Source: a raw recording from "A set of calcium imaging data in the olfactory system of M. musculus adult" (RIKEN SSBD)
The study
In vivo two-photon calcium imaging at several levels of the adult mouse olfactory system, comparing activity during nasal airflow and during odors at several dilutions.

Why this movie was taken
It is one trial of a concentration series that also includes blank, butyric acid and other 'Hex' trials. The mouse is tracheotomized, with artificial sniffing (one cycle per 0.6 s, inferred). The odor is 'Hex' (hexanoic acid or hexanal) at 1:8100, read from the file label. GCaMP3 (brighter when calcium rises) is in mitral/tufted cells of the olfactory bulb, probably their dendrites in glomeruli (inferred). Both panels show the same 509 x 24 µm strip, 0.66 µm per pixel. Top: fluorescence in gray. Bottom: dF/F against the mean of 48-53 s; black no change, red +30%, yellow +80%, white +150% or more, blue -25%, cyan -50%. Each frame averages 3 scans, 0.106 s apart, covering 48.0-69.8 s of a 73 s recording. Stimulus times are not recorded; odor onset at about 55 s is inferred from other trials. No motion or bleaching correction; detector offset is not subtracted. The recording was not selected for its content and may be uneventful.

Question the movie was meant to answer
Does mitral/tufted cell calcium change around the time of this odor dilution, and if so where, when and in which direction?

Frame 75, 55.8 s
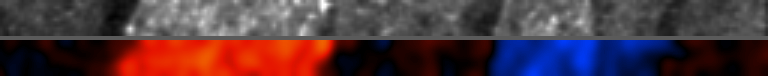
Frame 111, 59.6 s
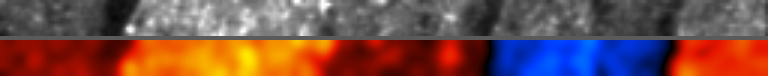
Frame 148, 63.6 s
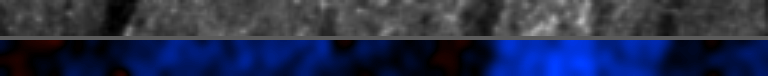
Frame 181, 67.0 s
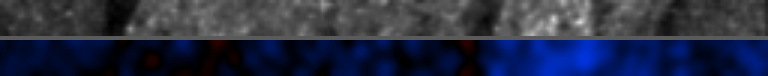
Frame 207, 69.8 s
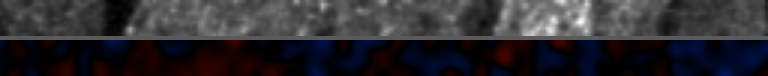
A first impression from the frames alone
Surrounding territories rise as the first excited glomerulus collapses. Seen: from 60.4 to 61.7 s the second glomerulus and flanking neuropil are fading, with part of the flank at or below its mean. At about 62.0-62.3 s the second glomerulus, the hot spot and the neuropil on both sides of the first glomerulus are raised again (notes: about +40%, +38% and +20%), while the first glomerulus falls through its mean and goes negative. Because the first glomerulus is below its mean at 62.3 s, its scattered light cannot explain the raised flanks at that moment. Inference: release from inhibition by the first glomerulus, an odor-off response, or an airflow transient at valve closure.

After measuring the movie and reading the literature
Neighbors' last odor beat outlasts first glomerulus
When odor ended in one mouse, the first glomerulus to respond lost its rhythmic calcium signal about one sniff before its neighbors did, and in the two weaker-odor trials of three the neighboring regions' next beat was larger than those just before; the cause is untested.

The cause of this event cannot be decided from these movies. G1's collapse and valve closure are one moment, there is one mouse and one trial per dilution, and nothing was silenced. The one release test I could run came out without support: during odor, smaller G1 beats are not followed consistently by larger neighbor beats (detrended r -0.53 to +0.55).

The observation itself holds. Between 61.76 s and about 62.0 s the left flank goes from +4 to +25%, the right from -1 to +17%, the hot spot from +4 to +30% and G2 from +11 to +38%, while G1 slides from +22% to zero and then below. Nothing moved, and G1's scatter cannot rise while G1 falls.

It is the next beat of the 0.6 s artificial sniff, and the preceding 'fade' is largely a sniff trough. In 3 of 3 Hex trials G1 switches on and off before the other excited territories, so much of the event is a late last beat. Its size is the unusual part: flanks and hot spot climb 1.8-2.3 times the preceding beats in 2 of 3 Hex trials (1:8100, 1:2700) and 0.75-1.02 times at 1:100. G2 climbs only 1.3-1.5 times, in 3 of 3. In the main trial these four excesses pass all 110 comparison sniffs, a set that leaves out odor onset and the sniffs around offset. A harmonic fit is less generous: the left flank passes in both weak trials, but the hot spot at 1:2700 and G2 at 1:8100 do not, and the left flank in butyric acid also passes.

Controls cut both ways. The blank shows no flank rise, but G2 gains as much as in the main trial (6.4 vs 6.3) and the suppressed pair rises, so valve or airflow may explain those. Butyric acid shows no flank overshoot by the rise measure, though its flanks had adapted. The territories correlate strongly and may share out-of-focus signal, so four regions are not four witnesses.

Processing: three-scan averaging leaves under six samples per sniff, so timing is good to about 0.1 s. Further smoothing and half-strip splits keep the ratio. Offset left in compresses dF/F but cannot create one large beat. The 48-70 s excerpt includes the whole event.

Release from early glomeruli (30%), a true off response (30%) and a valve transient (25%) remain close. The nearest opened paper, PMC12236928, shows early glomeruli suppressing later ones; OFF responses and rebound are known (PMC3578271). What is left as new is the enlarged last beat in 2 of 3 trials. The source paper was not available and may plot it.

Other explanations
Shares below, with release at 30%, refer to the size of the beat (b).
1) Odor-off or concentration-decrement response independent of G1 (about 30%). For: OFF cells, OFF glomerular regions and rebound after inhibition are published (PMC3578271). Against: no flank off-rise in butyric acid by the rise measure, though those flanks were adapted and had largely lost sniff modulation.
2) Airflow or pressure transient at valve closure (about 25% for the flanks, higher for G2, Sa and Sb). For: in the blank G2 gains 6.4, Sa 4.3, Sb 2.8 in that sniff, and G1 rises over 61-63 s. Against: blank L, R, hot and v2 gain -1.6 to +0.3. A mechanical gain on odor-active terminals remains possible.
3) Ordinary late last sniff, enlarged by chance (about 15%). For: weaker by the harmonic measure, one trial each. Against: L lies outside the null in both weak trials by both measures.
4) Shared out-of-focus signal, a question of how many territories rather than cause. For: similar absolute dF (L, R, hot, G2 0.046-0.052) and correlations of 0.76-0.95 in main, so they are not independent witnesses and the hot spot is not special. Against field-wide light: vessel v1 does not rise; in butyric acid L and R reach about +120-140% while G1 and Sa/Sb stay low.
5) Motion, focus or display fault: not found.

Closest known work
Nearest: PMC12236928 (passages opened): mitral/tufted cells of later-activated glomeruli are suppressed by earlier-activated ones within a sniff, by optogenetic pulses and mixtures. Same: early-over-late inhibition. Left as new: an enlarged last beat in late territories at odor end, in 2 of 3 trials, cause untested.
PMC3578271 (opened): OFF responses in 3% of responding juxtaglomerular cells and 2% of glomerular regions; rebound firing after odor inhibition in 4 of 7 neurons. Same: rise at odor end. Differs: OFF-only or inhibited cells, whereas these territories are excited during odor.
PMC6397952 (opened): concentration-change coding per sniff; almost all such responses fell with decrements, opposite in sign.
PMC4219419 (opened): mitral cell transients start later (0.5-2 s) than tufted (<0.5 s). Same: late onset; no offset overshoot in the passages read.
PMC6597857 (opened): artificial inhalation, diverse latencies.
PMC3610170 (opened): apparent offset responses from sniff bursts in awake mice; less likely here with a steady 0.6 s rhythm, though flow was not recorded.
PMC11908152 (opened): no match for offset or rebound.

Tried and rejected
Motion or focus change: at most 0.3 px in main. Scattered light from G1: G1 falls and adjacent v1 does not rise. Featureless 'neuropil' flanks: odor-tuned, about +120-140% in butyric acid. Fixed within-sniff phase lag as the whole story: phases during Hex differ by 0.03-0.11 s (0.09-0.15 for the pair), so the delay is in the envelope. Prompt release of the suppressed pair: small bump only. Trade-off of G1 and neighbor beats during odor: tested, not found. Shifting the measuring window changed nothing and was uninformative. Gray-panel dF/F gives larger values (G2 +84%, hot +64%); decoded values used.

